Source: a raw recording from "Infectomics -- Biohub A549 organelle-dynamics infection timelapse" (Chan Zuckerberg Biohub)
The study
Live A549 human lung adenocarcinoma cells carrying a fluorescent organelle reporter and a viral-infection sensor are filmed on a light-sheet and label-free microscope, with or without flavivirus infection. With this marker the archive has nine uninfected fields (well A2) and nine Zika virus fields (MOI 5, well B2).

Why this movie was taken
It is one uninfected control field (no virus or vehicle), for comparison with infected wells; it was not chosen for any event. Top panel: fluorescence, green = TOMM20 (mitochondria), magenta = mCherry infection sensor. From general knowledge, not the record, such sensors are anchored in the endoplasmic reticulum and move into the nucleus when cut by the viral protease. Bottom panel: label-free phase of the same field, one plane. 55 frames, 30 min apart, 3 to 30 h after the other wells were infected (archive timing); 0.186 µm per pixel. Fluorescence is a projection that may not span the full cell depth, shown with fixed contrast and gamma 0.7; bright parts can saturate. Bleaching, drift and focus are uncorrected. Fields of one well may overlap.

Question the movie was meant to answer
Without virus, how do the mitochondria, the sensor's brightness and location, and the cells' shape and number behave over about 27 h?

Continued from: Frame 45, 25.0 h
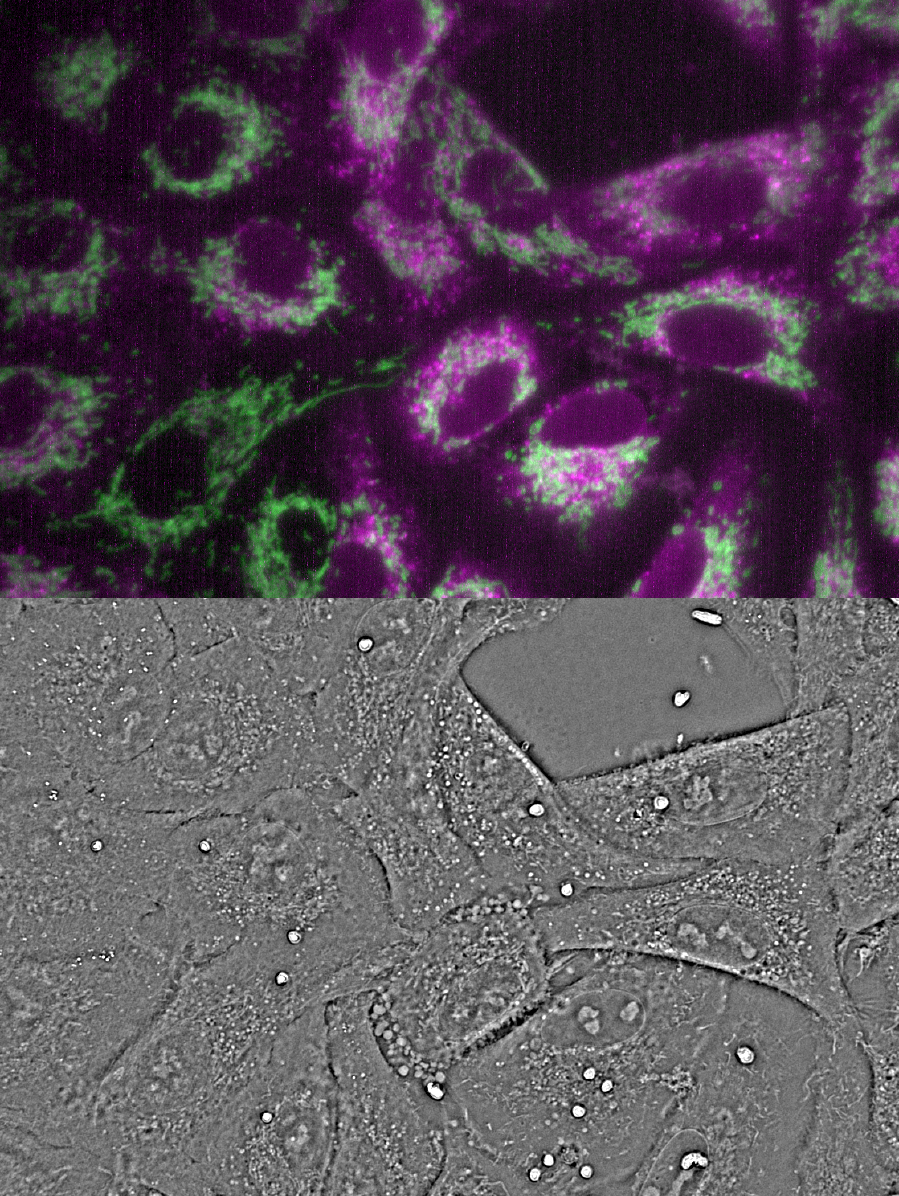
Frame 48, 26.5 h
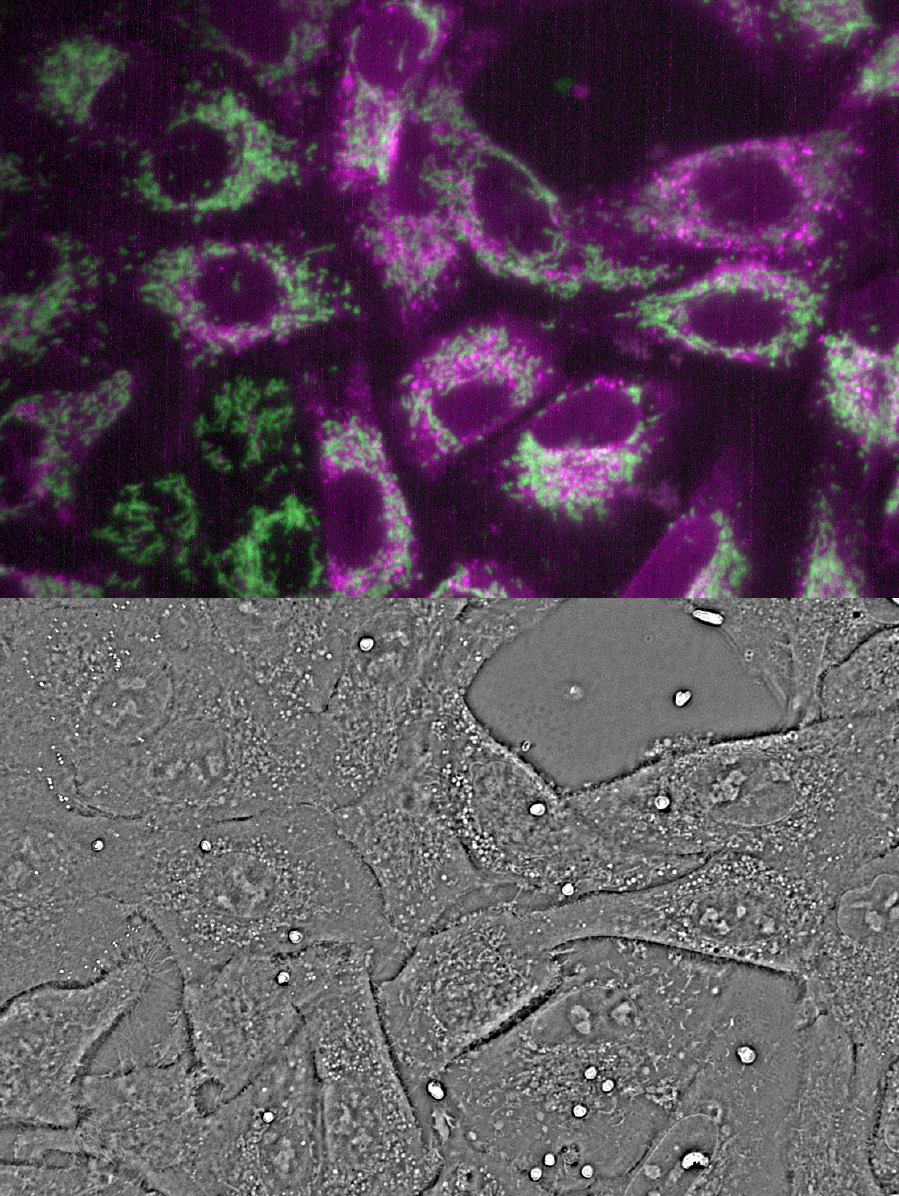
The larger dark-nucleus cell divides, so its extended process at 25.0 h was short-lived rather than lasting polarity. It still has a nuclear outline ringed by mitochondria at 25.5 h, while its long strand shortens. By 26.0 h it has pulled in, leaving retraction fibres, and its mitochondria are short and dispersed. By 26.5 h two separate mitochondrial groups mark the likely daughters, already flattening. As in the 12.0 h division, fission and dispersal probably help both daughters inherit mitochondria. Neither daughter shows evident mCherry, as expected if the parent made little sensor: mitosis raises nuclear mCherry only where a sensor pool exists to recapture.

Beside them, the cell at the left margin becomes steep-edged and angular, facing a fan of fibres; retraction is likely.

The former paired-nucleus cell loses its vesicles by 25.5 h, thickens with surface blebs again at 26.0 h, then spreads smoothly. Its nucleus keeps mCherry, so reversible contractility fits better than mitosis or death. The left-centre cell closes its mitochondrial ring.

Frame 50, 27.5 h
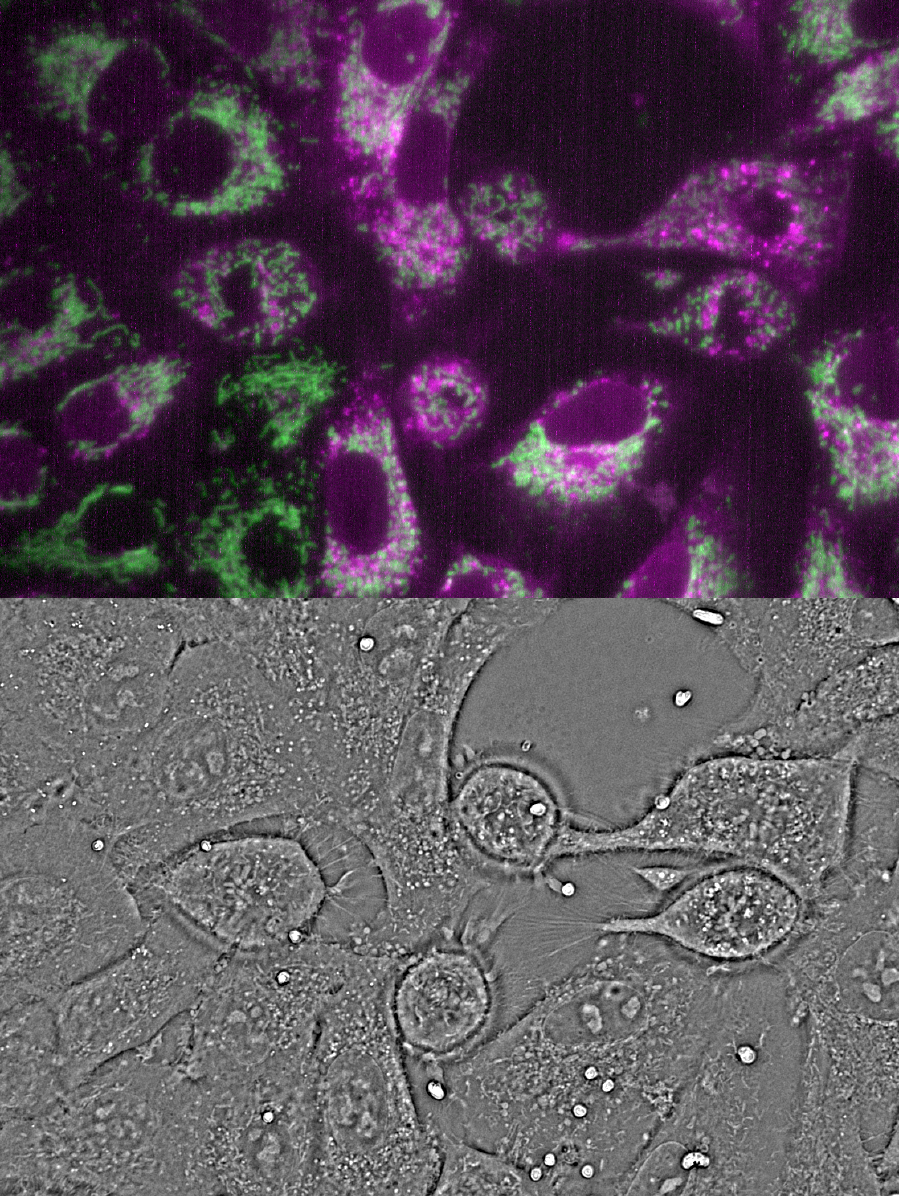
Five cells probably enter mitosis within an hour, the busiest burst in this control. By 27.0 h the large central cell and the neighbour below it have rounded up. By 27.5 h the left-centre, elongated and granule-rich cells retract, the last two leaving long tethers. Retraction fibres, lost nuclear outlines and short, dispersed mitochondria match the earlier divisions, and dark slits in the left-centre and elongated cells are probably metaphase plates. The granule-rich nucleus is rounder at 27.0 h, then loses most of its diffuse mCherry, as envelope breakdown would cause. Death or shared stress could also round cells, and no anaphase is yet visible in these five, but the organised mitochondria argue against death. Partial synchrony by chance or from culture handling is possible.

The left-margin cell's retraction at 26.5 h now looks mitotic: two angular bodies at 27.0 h become two spread cells with nuclear mCherry. The dark-nucleus daughters rebuild filamentous mitochondria, still without evident sensor.

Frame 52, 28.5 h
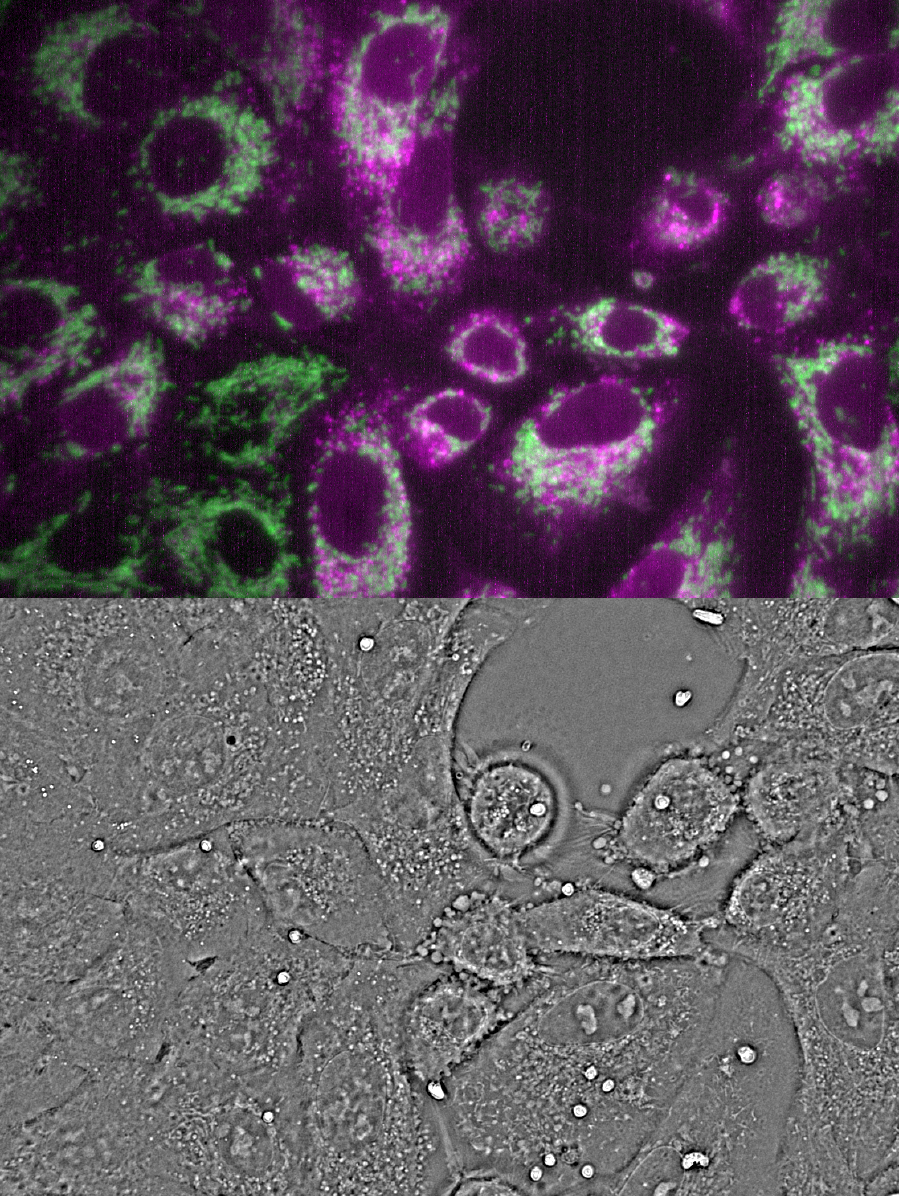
Four of the five rounded cells divide, which confirms mitosis and rules out death for them. By 28.0 h the left-centre cell, the elongated cell and the lower rounded cell are each two daughters, while the granule-rich cell is constricted at its waist and separates by 28.5 h. Surface blebs on the lower pair at 28.0 h, then on several daughters, probably reflect cortical pressure during cytokinesis and respreading.

The large central cell is still round, with short, dispersed mitochondria, at least 1.5 h after rounding. Its spindle checkpoint may be unsatisfied, though mitotic duration varies and no plate is resolved.

Diffuse nuclear mCherry returns within this hour, clearly by 28.5 h in the lower and elongated pairs, again consistent with recapture by re-forming nuclei without virus. Mitochondria close into thin rings around the lower pair's nuclei. One elongated-cell daughter shifts several micrometres from its sister and flattens into a spindle with a perinuclear network, whereas the sister forms a one-sided cap, so daughters re-polarise independently.

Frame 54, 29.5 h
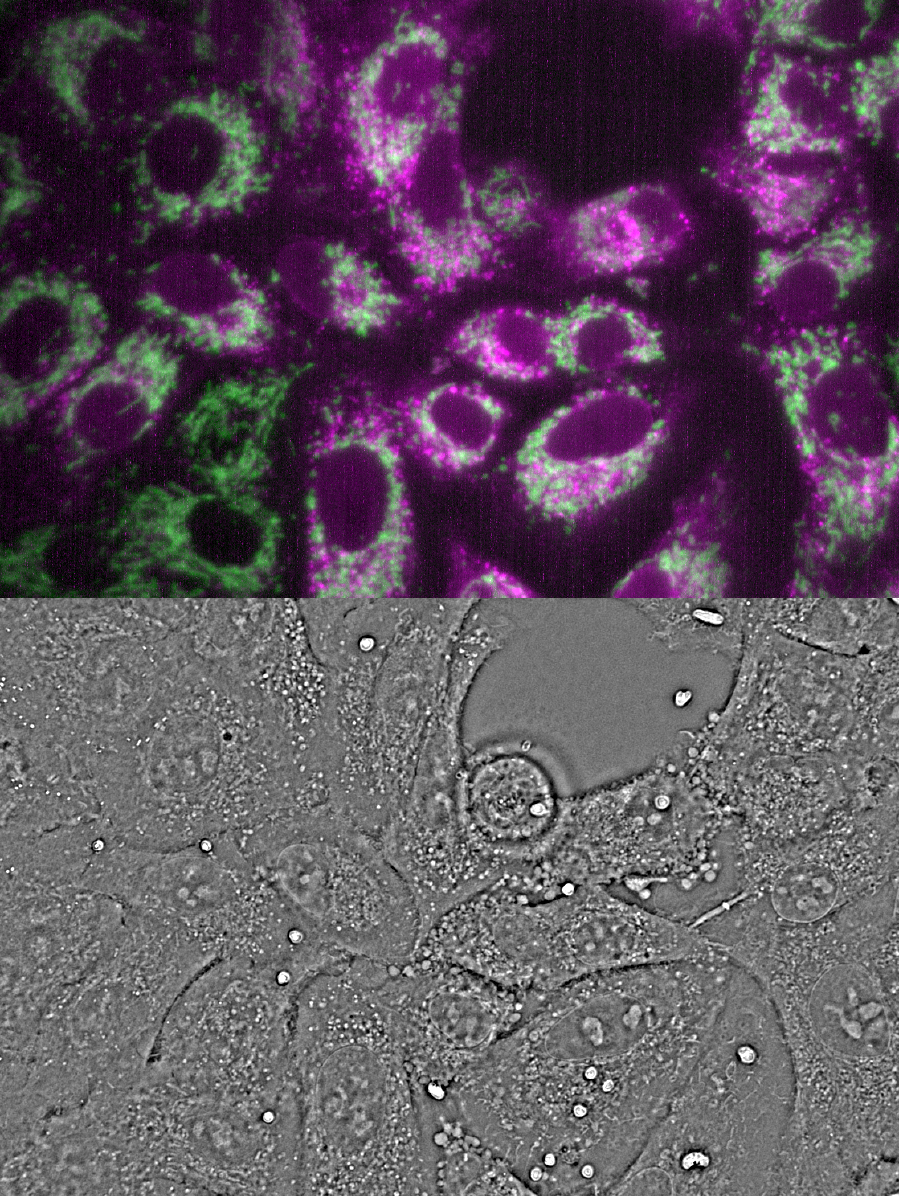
The eight newborn daughters are returning to interphase, while the large central cell is still round and unresolved. The left granule-rich daughter flattens quickly, mostly by 29.0 h, when it already touches the round cell and closes the lower side of the open gap. Its nucleus reappears, off-centre and with faint mCherry, and sensor is concentrated beside it. Nuclei become rounder and nucleoli clear in the cap-bearing elongated-cell daughter, again with diffuse mCherry, as expected from nuclear re-formation without virus.

In the lower pair, the upper daughter keeps its mitochondrial ring at 29.0 h, then opens it into a one-sided cap as its nucleus comes against the neighbouring spindle daughter. Its sister keeps a ring, so contact probably drives this asymmetry.

The large cell has now been round for about 2.5 h. Its mitochondria look thread-like around a dark centre at 29.0 h and its rim stays smooth, but since 27.0 h its outline has narrowed from about 22 to 16 µm and the TOMM20 area in view has roughly halved. It could be standing taller beyond the imaged depth, as in a delayed mitosis, or beginning to shrink toward death; neither anaphase nor a re-formed nucleus is visible.

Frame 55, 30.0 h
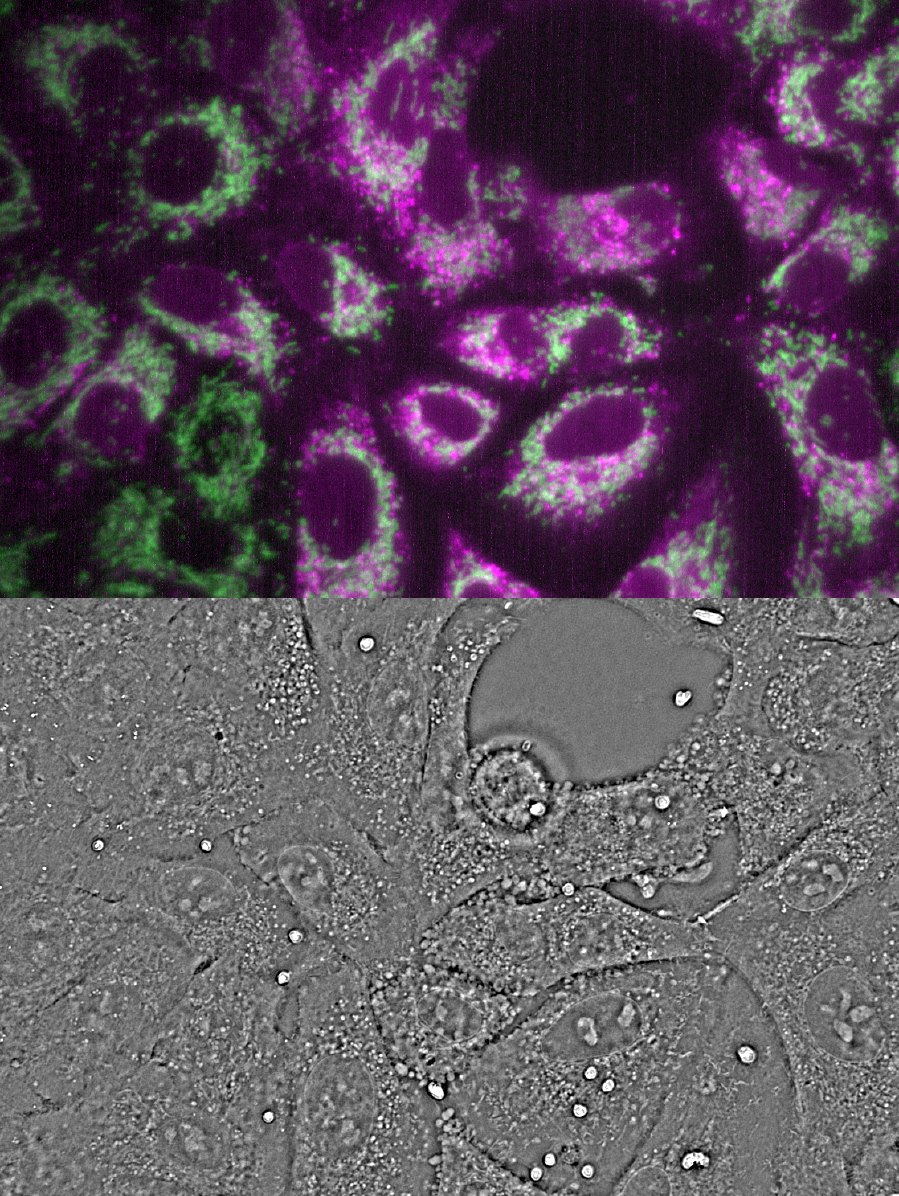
The large central cell remains round about 3 h after rounding, with no anaphase or re-formed nucleus. Its smooth rim turns beaded, its outline is the narrowest yet at about 16 µm, and its imaged mitochondria shrink to a few short filaments, about a third of the TOMM20 area at 27.0 h. Cortical blebbing could explain the rim, and a tall cell extending beyond the imaged depth could hide mitochondria. Mitotic delay remains plausible, but the steady decline makes early death harder to exclude, and its fate is unresolved.

Around it, interphase cells keep changing shape. The upper dark-nucleus daughter withdraws its pointed mitochondrial strand into a broad, irregular ring as its steep margin flattens. Two left-centre daughters draw their mitochondria into wedges, one lining the nucleus's lower edge. The lower-pair daughter with a closed ring keeps it while its nucleus turns more horizontal.

Nuclear mCherry shows no clear new rise. Across these 27 h, uninfected cells repeatedly divided, reversibly rearranged their mitochondria and mostly kept cell-specific nuclear sensor levels, disturbed by mitosis and, in the spindle-shaped cell, by a slow early rise. No death was confirmed, while migration across the field's edges makes visible cell number an imperfect measure of growth.

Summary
In these uninfected A549 cells, mitochondria follow cell shape, while mitosis periodically resets their network and the sensor's nuclear pool. From 3.0 to 11.0 h the cells spread, migrate and press on neighbours. Their mitochondria interconvert between rings, caps and strands, probably by microtubule transport into whatever space the nucleus and contacts leave. Joint shifts of all cells at 6.0–8.0 h are stage drift shared by both wells, not collective migration.

A division at the upper margin (9.0–9.5 h), a probable one at the left margin (9.5 h), two at 12.0 h, probable ones by 15.0 and 17.5 h and another by 26.5 h show the cycle. Cells retract and, where resolved, carry short, dispersed mitochondria; daughters then flatten and rebuild caps or rings. Where a sensor pool exists, diffuse nuclear mCherry is lost and then returns, consistent with envelope breakdown and recapture by re-forming nuclei.

From 27.0 h mitosis surges: a left-margin cell divides, then four of five rounded cells do so by 28.5 h. The fifth, the large central cell, is still round at 30.0 h, with its outline and visible mitochondria shrinking. By then a crowded sheet has replaced most of the open substrate.

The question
The movie answers it partly. Mitochondria remain reversible networks, with marked fragmentation mainly at mitosis (9.0, 12.0, 26.0–28.5 h). Many look sharper and more granular after 23.5 h, but TOMM20 and sensor signals brighten together then in the other control fields too, so focus or acquisition explains at least part of it. Cell shape is variable, and blebs, vacuoles and rounding occur without virus. Visible cells rise from roughly 15 to 27 (3.0 versus 30.0 h), through division and traffic across field edges; no death is confirmed.

The sensor is fairly stable within each cell but not constant. Above background, diffuse nuclear mCherry stays within about 15% in the granule-rich cell to 13.5 h, rises by about a quarter and then returns in the large central cell, nearly doubles in the spindle-shaped cell from 3.0 to 9.0 h without mitosis, and stays absent in the dark nuclei. A measured daughter overshoots its parent by about 30% just after mitosis and returns to the parent's level by 14.5 h. In one infected field, by contrast, bright nuclear mCherry fills many nuclei by 20 h. A drifting background, focus, one unresolved fate and one main field limit the answer.

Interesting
1. Nuclear sensor depends on cell history. It recovers and briefly overshoots after mitosis, rises slowly in one interphase cell, and is not evident in the low-sensor cells or the daughters at 26.5 h. Mitotic recapture is fairly secure; the slow rise and inherited low expression are tentative. In HeLa cells, unfused mCherry also enters nuclei, apparently through pores and autolysosomes [PMC13399571], which offers one route. Test: track nuclear-to-cytoplasmic ratios through lineages, with a cleavage-resistant sensor and a DNA or envelope marker.

2. Sensor puncta increase two- to fourfold from 23.5 to 30.0 h in all four control fields examined, while TOMM20 brightens about 1.5-fold. The first step, by 25.0 h, is shared by both markers and is probably optical; a further rise could reflect lysosomal mCherry, which persists in acid compartments [PMC3931630], crowding or light stress. Confidence is moderate for some real rise and low for a mitochondrial change. Test: hold focus, label lysosomes, vary light dose and plating density, and measure network length in three dimensions.

3. One cell stays round for about 3 h while neighbours divide within roughly 1.5 h, amid a mitotic burst. Sampled views of three other control fields show no comparable burst from 26 to 30 h, so it looks local rather than culture-wide. Its cause, and whether the round cell is delayed or dying, are uncertain. Test: film longer with chromosome and caspase reporters, vary light exposure, and compare mitotic timing across all control fields against chance.

